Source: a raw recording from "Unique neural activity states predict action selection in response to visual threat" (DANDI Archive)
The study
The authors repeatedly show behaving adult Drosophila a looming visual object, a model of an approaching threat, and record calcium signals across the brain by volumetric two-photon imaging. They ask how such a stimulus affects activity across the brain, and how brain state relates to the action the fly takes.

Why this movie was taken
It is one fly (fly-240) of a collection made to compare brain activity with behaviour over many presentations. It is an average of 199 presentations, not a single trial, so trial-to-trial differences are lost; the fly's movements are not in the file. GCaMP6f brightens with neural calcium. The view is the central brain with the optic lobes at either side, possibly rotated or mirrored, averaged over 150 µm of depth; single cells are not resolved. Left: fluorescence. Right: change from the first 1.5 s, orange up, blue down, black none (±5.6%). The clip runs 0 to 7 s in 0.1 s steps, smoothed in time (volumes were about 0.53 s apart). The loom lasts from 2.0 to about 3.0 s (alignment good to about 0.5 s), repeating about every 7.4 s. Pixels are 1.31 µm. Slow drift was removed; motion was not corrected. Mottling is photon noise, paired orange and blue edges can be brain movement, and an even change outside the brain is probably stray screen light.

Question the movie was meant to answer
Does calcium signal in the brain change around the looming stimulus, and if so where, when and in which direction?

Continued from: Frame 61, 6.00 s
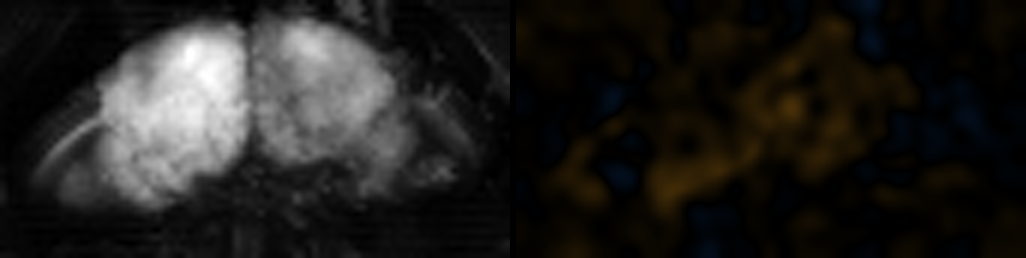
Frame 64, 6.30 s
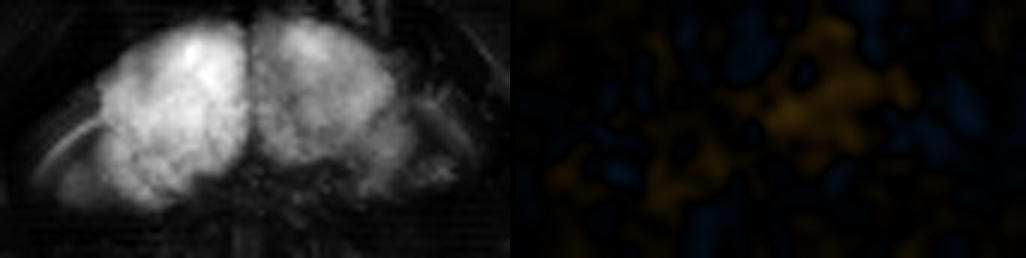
The brain's weak late rise is now subsiding, most clearly in the brighter hemisphere, about 3.3 s after expansion should have ended. Calcium along that hemisphere's lower medial margin falls steadily back toward baseline, and the band that joined the two halves breaks up at the midline. Tissue near its upper midline dips slightly below baseline, at about the place where the earlier interior deficit lingered. The dimmer hemisphere keeps most of its weak excess, so the decline is not uniform.

A fading arousal, walking or recurrent component could do this, but so could slow background fluctuations. The repeated dip near the upper midline might mark neurons whose ongoing activity wanes, or simply tissue sensitive to small tilts; with a similar faint deficit persisting below the brain, I would not call it inhibition. In the dimmer hemisphere, the earlier spot has filled in, and a different small dip, about 45 µm nearer the upper margin, falls below baseline. Such dips therefore come and go in different places, which fits background fluctuation better than suppression of one group of neurons. Neither lateral focus returns.

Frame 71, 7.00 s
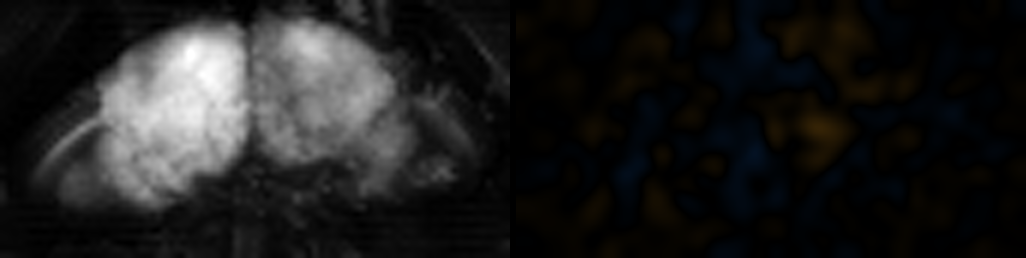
The brain has returned to roughly its between-threat state about 4 s after expansion should have ended, leaving only weak, patchy deviations of both signs. The late rise breaks up in the dimmer hemisphere too: the small dip in its upper part enlarges toward the midline and, by 6.8 s, joins the dip near the upper midline, splitting the excess into upper and lower patches. The lower patch brightens slightly, while calcium near the lower midline slips below baseline. This dip lasts longer than a brief flicker, but it remains too weak to establish inhibition. Fading arousal, walking-related activity or ordinary background could produce this mosaic.

The faint deficit over the dimmer side's optic lobe largely clears, again favouring background over visual suppression. With looms every 7.4 s, this moment falls just before the clip's starting phase. The patches here resemble those at the start in place as well as size, so weak, slow activity probably runs on into the next cycle, although the mean response has gone. The clearest loom-linked change therefore remains the early bilateral lateral rise, probably visual projection drive plus nearby targets; late rises and deficits remain uncertain.

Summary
In flies, looming-sensitive visual projection neurons such as LC4 and LPLC2 carry motion signals from the optic lobes to glomeruli in the lateral central brain (PMC5293491), where they drive downstream and descending neurons such as the giant fiber (PMC10263144). Here, GCaMP6f reports their pooled calcium with that of many other cells. From 0 to about 2 s, the brain showed only weak, patchy deviations. From about 2.2 s calcium rose, and by 2.5 to 2.6 s two lateral foci stood out, one in each hemisphere, with weaker rises medial to them. Foci and medial regions reached half height together, near 2.74 s, and peaked around 3.0 to 3.1 s, with fluorescence up about 9 to 11% at the foci and 4 to 5% medially. The response was declining by 3.2 to 3.3 s and faded by about 3.9 s, sooner in the brighter hemisphere, where a medial deficit appeared and then shrank. A weak rise crossed the midline from about 4.5 s, was largest near 5.2 s, declined after 5.8 s and broke up by 6.3 s. By 7.0 s the brain was patchy again. The transient fits expansion-driven input, with downstream or behaviour-linked activity probably added.

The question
Yes, partly answered. Calcium rises around the loom, chiefly at both lateral margins of the central brain and in tissue medial to them. The rise is clear at 2.80 s, absent at 0.00 s, and receding at 3.40 s. Its near symmetry and timing make sideways movement or stray light poor explanations, and averages from four other flies also rise on both sides at this time, three of them with clear lateral and medial parts. Decreases are less certain: the medial deficit in the brighter hemisphere at 3.40 s could be reduced firing or uncorrected movement. A whole-brain shift of about 0.2 µm is too small to explain its edge, but a local one of about 0.7 µm could. The late rise is about twice the pre-loom fluctuations in mean size (0.6 against 0.3%), and neither the small shift nor outside light accounts for most of it; still, its timing and size vary widely between flies, so a link to the loom is unproven. Latency is blurred by slow volumes and smoothing, and neither cell types nor the link to action can be read.

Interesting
1. The response has two parts: lateral foci and separate medial maxima (2.8 to 3.0 s). These could be the lobula complex and the visual glomeruli, glomeruli and their targets, or partly movement-linked activity. I am fairly confident they are spatially distinct, but not of their identity, and no delay between them is resolved. Test by registering the volumes to a brain atlas and by faster imaging of LC4 and LPLC2 dendrites and axons, then silencing them, while recording behaviour.

2. The brighter hemisphere loses its response sooner and develops a medial deficit (3.2 to 3.7 s). This could mean lateralised inhibition or an asymmetric view of the loom; local movement or tilt is a strong alternative. The asymmetry is visible, but the stronger side and the deficits differ between flies, so my confidence in inhibition is low. Test with a calcium-insensitive red reference, motion correction and looms from each side.

3. The weak rise across the midline outlasts the lateral foci (4.5 to 5.8 s). It could reflect arousal or walking after the threat, since walking raises activity across the fly brain (PMC6395010). Confidence is low. Test by sorting single trials by action, adding omitted looms and varying the interval.

